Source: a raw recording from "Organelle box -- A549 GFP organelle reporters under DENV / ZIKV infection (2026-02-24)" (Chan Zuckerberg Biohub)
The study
Live human lung adenocarcinoma cells (A549), each well carrying one GFP-tagged organelle marker, were imaged in 3D every 6 h on a spinning-disk confocal in two uninfected wells, one Dengue-virus well and one Zika-virus well. The collection allows organelles and cell shape to be compared across these conditions.

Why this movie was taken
It is one of nine Zika fields with this marker (well D2), not chosen for what it shows. Left: GFP-TOMM70, marking the mitochondrial outer membrane, as a maximum projection that may not span the whole cell depth (gamma 0.7, fixed contrast; the brightest parts can saturate). Right: label-free phase of the same field, one plane. Four frames, at 0, 6, 12 and 18 h after the first; 0.352 µm per pixel. Filming began a few hours after virus was added; exact delay and dose are not given. No channel reports which cells are infected, and cells can move, divide or detach unseen between frames. Bleaching, drift and focus are uncorrected. Fields of one well may overlap and are not independent replicates.

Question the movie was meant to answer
Do the mitochondrial marker's distribution and brightness, and the cells' shape and number, change over 18 h in a Zika-exposed well, and does any change differ from uninfected wells?

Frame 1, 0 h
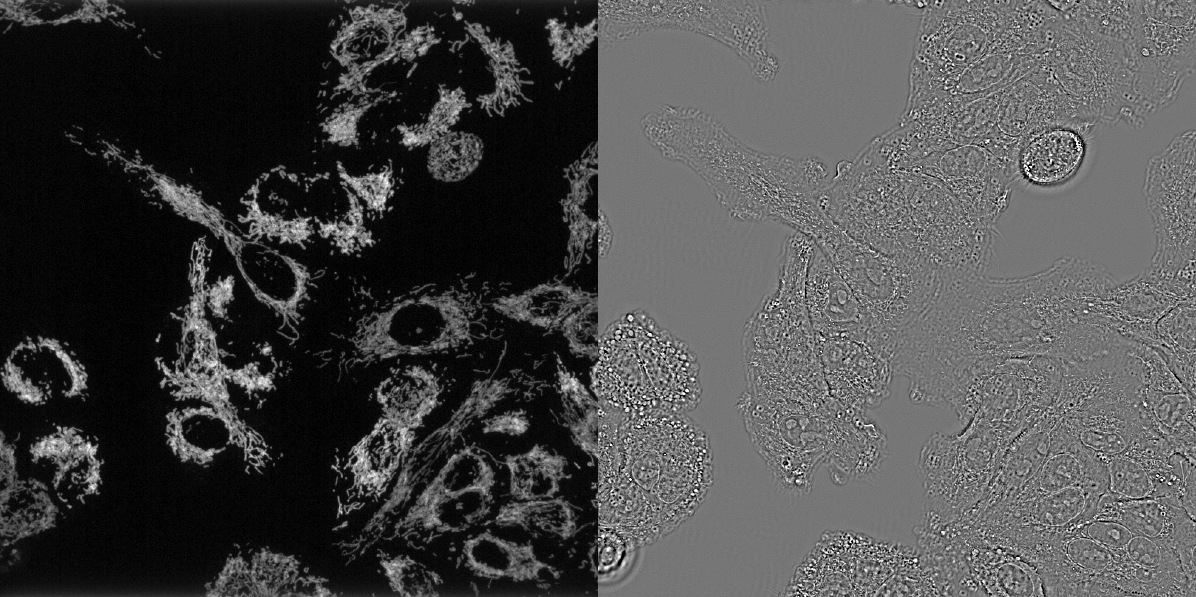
These A549 lung epithelial cells carry GFP on TOMM70, an outer-membrane receptor that helps bring newly made proteins into mitochondria. Mitochondria normally fuse, divide and travel along microtubules, so their shape and placement reflect metabolism, stress and cell shape. Zika virus replicates on remodelled ER membranes, which contact mitochondria. In other work, Zika fragmented mitochondria in retinal and neural cells but was reported to elongate them in a liver line [PMC7381349, PMC7785723], and TOMM70 also relays antiviral signalling from MAVS [PMC7583919]. The experiment asks whether these networks, and the cells themselves, change as exposure continues.

At this first time point most cells are spread and attached in islands, with no widespread rounding or loss. Many hold dense, tubular networks that encircle the dark nucleus and thin out toward the edge, and in elongated cells the tubules run along the long axis, probably following microtubules. Other cells gather mitochondria into compact clumps on one side of the nucleus, or have shorter pieces. Two cells are rounded: one beside the upper island, with mitochondria spread throughout and no clear nuclear space, and one below the island at the left edge. Either could be entering division or losing adhesion. The cells at the left edge are rich in refractile granules or vacuoles. This variety exists already, and without an infection marker or an earlier frame it cannot be assigned to Zika.

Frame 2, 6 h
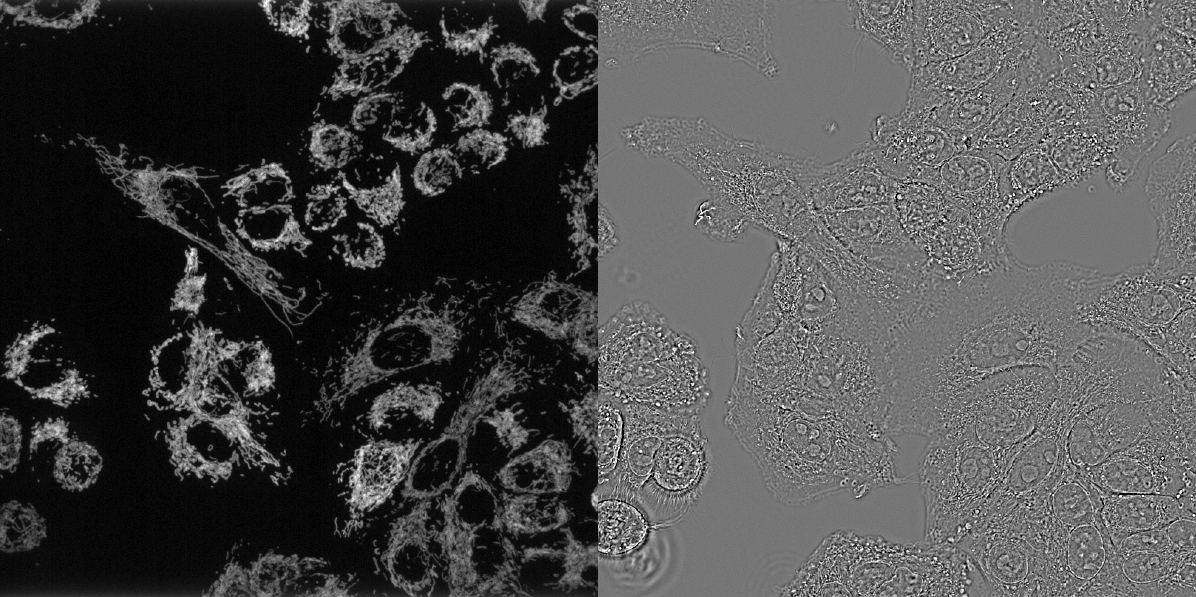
The cells keep growing and rearranging, with no general mitochondrial collapse. In the upper island, more and smaller mitochondrial rings and crescents now surround individual nuclei. The rounded cell at its edge is gone, and two adjacent, flattened cells with similar networks lie close by. This favours division over loss of adhesion, although neither the split nor the cell's path was seen. Other close pairs there may also be daughters, but cell movement could bring them together too.

The elongated cell has shifted its nucleus toward its outer end, and long parallel tubules now fill the opposite arm, probably transported and stretched along microtubules. In the broad central cell the perinuclear network persists, while more short pieces lie toward its edge, suggesting local fission or altered transport.

Rounded, refractile cells have increased in the lower-left island; mitosis, stress or early detachment could explain this. Uninfected cells may also do all of this, so none of it can be assigned to Zika.

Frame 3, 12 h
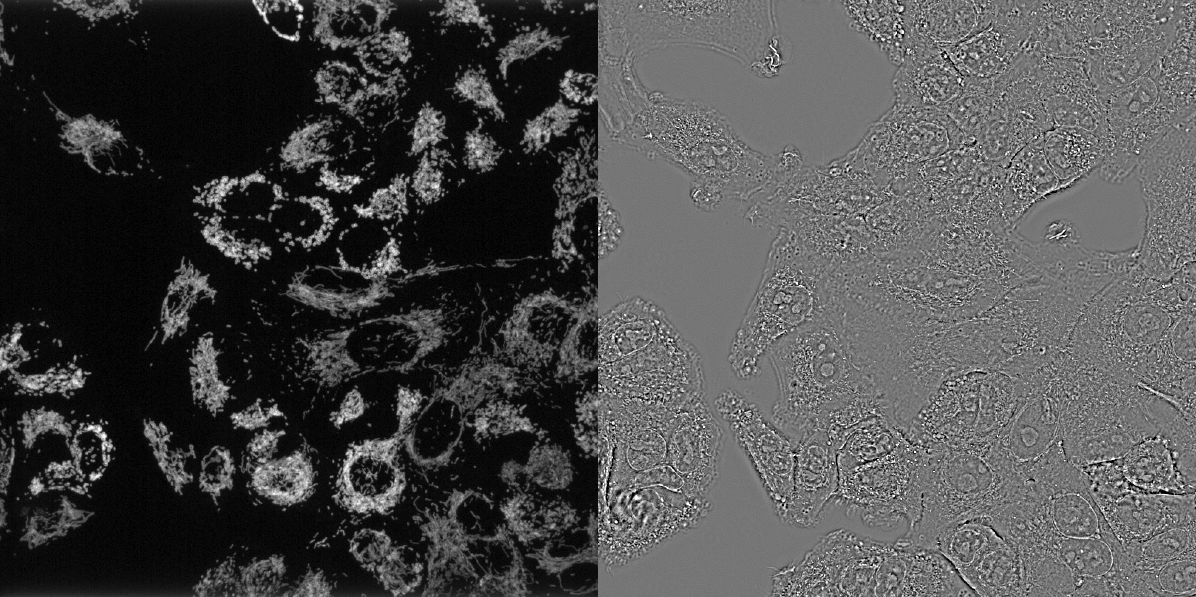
Mitochondria are shortening and rounding in many cells, while some neighbours keep intact networks. The change is clearest along the lower edge of the upper island, where several cells now hold short, rounded mitochondria around large unlabelled areas, where tubules and short rods dominated at 6 h. It reaches further, too: mitochondria-rich patches with little filament alignment rise from about 23% to 39% of those in the field. Some of the rounded mitochondria look hollow. TOMM70 outlines the outer membrane, so a thick, globular mitochondrion can show a dark centre without being a true doughnut. In other cells, loss of membrane potential turns tubules into indented globules without fission [PMC5762872], so swelling, fission or both could act here. Infection could cause this, but so could other stress, and no marker identifies infected cells. The broad central cell keeps its fine tubules, so the response differs from cell to cell.

The elongated cell's long arm is gone: a compact network lies at its outer end, and a separate cell with parallel tubules lies above the central cell. Division or retraction plus migration could explain this.

The lower-left cells are mostly flattened again, favouring transient rounding, perhaps mitosis, over widespread detachment. The overlapping cluster beside them has spread into more separate networks, consistent with continued growth and movement. Two cells below the central one carry bright, dense networks. Cells as bright or brighter occur in uninfected wells, so reporter level or overlap in the projection may explain them as well as stress.

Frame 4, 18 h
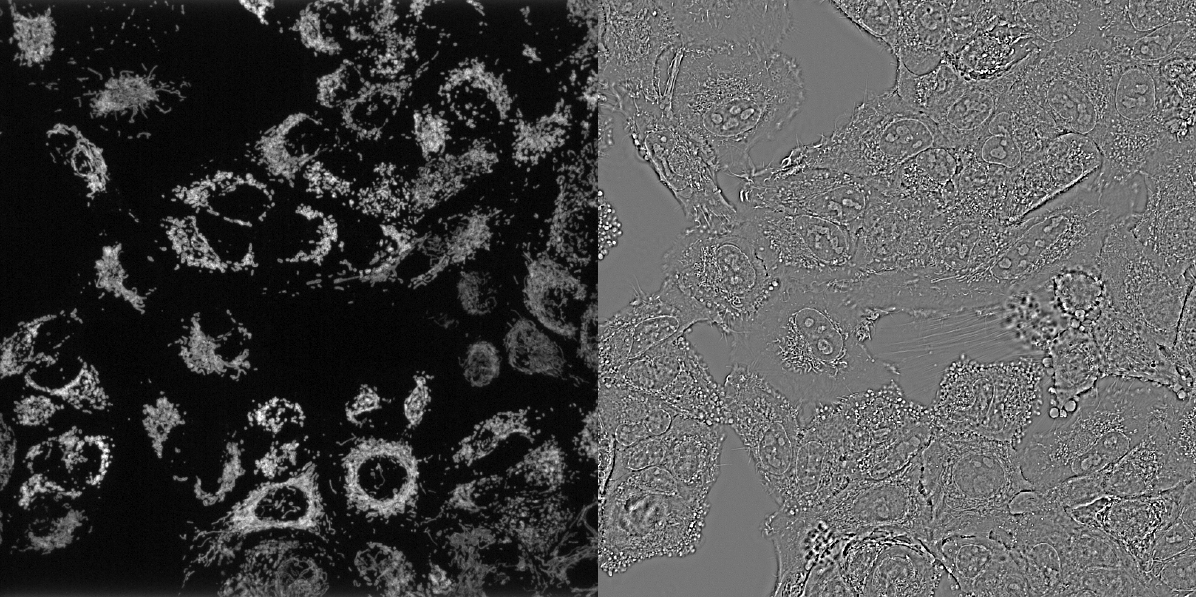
Mitochondrial fragmentation spreads further through the field. Along the lower edge of the upper island the cells still hold short rods, ovals and rounded, dark-centred mitochondria, with no return to long tubules. Neighbouring cells in that island and others below the central area now carry swarms of separate short pieces. Patches with little filament alignment rise from about 39% to 51%, although some cells keep intact perinuclear networks. Sustained fission, weaker fusion or swelling could each produce this, and TOMM70 alone cannot separate them.

The broad central cell has given up its territory. Its tubular network is replaced by bare substrate crossed by thin parallel strands, probably retraction fibres, leading to two contracted, touching cells bordered by blebs. Each holds one small, dim, compact mitochondrial mass. They could be daughters of the central cell: in an uninfected well, dividing cells and newly separated pairs also bleb, and a cell in anaphase is ringed by similar fibres. Injury with contraction of the cell and a neighbour remains possible, especially with the cluster of refractile vesicles beside them. The steps went unseen, so neither is established.

Elsewhere the sheet keeps closing. Cells have covered most of the notch beside the upper island, and a broad, flat cell with radiating tubules now occupies ground that was bare near the former elongated cell. Most cells stay attached, though more of them carry refractile granules at their edges. The response still differs from cell to cell, and no marker here ties it to infection.

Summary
Mitochondrial networks are shaped by fusion, fission, microtubule transport and the form of the cell. TOMM70 reports their outer membrane. At 0 h, most of these A549 cells are attached, and they already vary from long tubular networks to compact clumps. By 6 h the upper island holds more, smaller perinuclear networks. A rounded cell at its edge has been replaced by an adjacent pair, which fits division, though none was seen. At 12 h, mitochondria shorten and round up in many cells, most clearly along that island's lower edge, while the broad central cell keeps fine tubules. Transient rounding at lower left has largely resolved, favouring mitosis over mass detachment. By 18 h fragmentation has spread rather than reversed, beside cells with intact networks. Cells have covered most of the bare notch beside the upper island, but the central cell's territory has become a new gap, with probable retraction fibres leading to two contracted, blebbing cells. Division or damage could explain this. The population keeps spreading, while mitochondrial responses differ from cell to cell.

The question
Mitochondrial distribution changes, mainly after 6 h. Mitochondria-rich patches with little filament alignment make up 22, 23, 39 and 51% at 0, 6, 12 and 18 h. Brightness does not: the median signal within mitochondria stays within about 5%. Cell shape changes through rounding, spreading and local withdrawal. Cells occupy more of the field, but division and migration are not separated and cells were not counted.

This movie alone cannot answer the second part, but other fields suggest a difference. The low-alignment share rose in two more fields of this Zika well (16 to 51% and 19 to 39%) and not in three fields from two uninfected wells (22 to 19%, 20 to 22% and 31 to 18%). The area occupied by TOMM70 signal grew 12–24% in the Zika fields and 38–56% in the uninfected ones. Fragmentation agrees with Zika studies in retinal and neural cells [PMC7381349, PMC7785723]. All the Zika fields share one well and infected cells are unmarked, so a well effect is not excluded. Rounding, division, bright cells and sheet spreading also occur without virus.

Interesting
1. Fragmentation builds between 6 and 18 h in some cells while neighbours keep tubules. Infected and uninfected cells side by side could produce this mixture, as could uneven stress. I am fairly sure of the shift, much less of its cause. Viral antigen staining of the same cells afterwards, in replicate wells, would test it. The dark-centred forms could be swollen globules or true doughnuts; matrix and membrane-potential dyes at higher resolution would separate these.

2. Refractile granules, abundant in the left cells at 0 h, line more cell margins by 18 h. They could be lipid droplets, endolysosomes or vacuoles. Bright granules rose about 87% here, against 24–36% in two other Zika fields and 25–49% in uninfected ones, so this is not consistently a Zika effect; phase focus may add to it. Neutral-lipid and lysosome dyes in matched wells would identify them.

3. The central cell keeps its network at 12 h but has left its territory by 18 h, near two blebbing cells with small, dim mitochondrial masses. Dividing cells in an uninfected well show the same blebs and fibres, so division is at least as likely as injury. Frequent imaging with DNA, caspase and membrane-integrity reporters would decide.

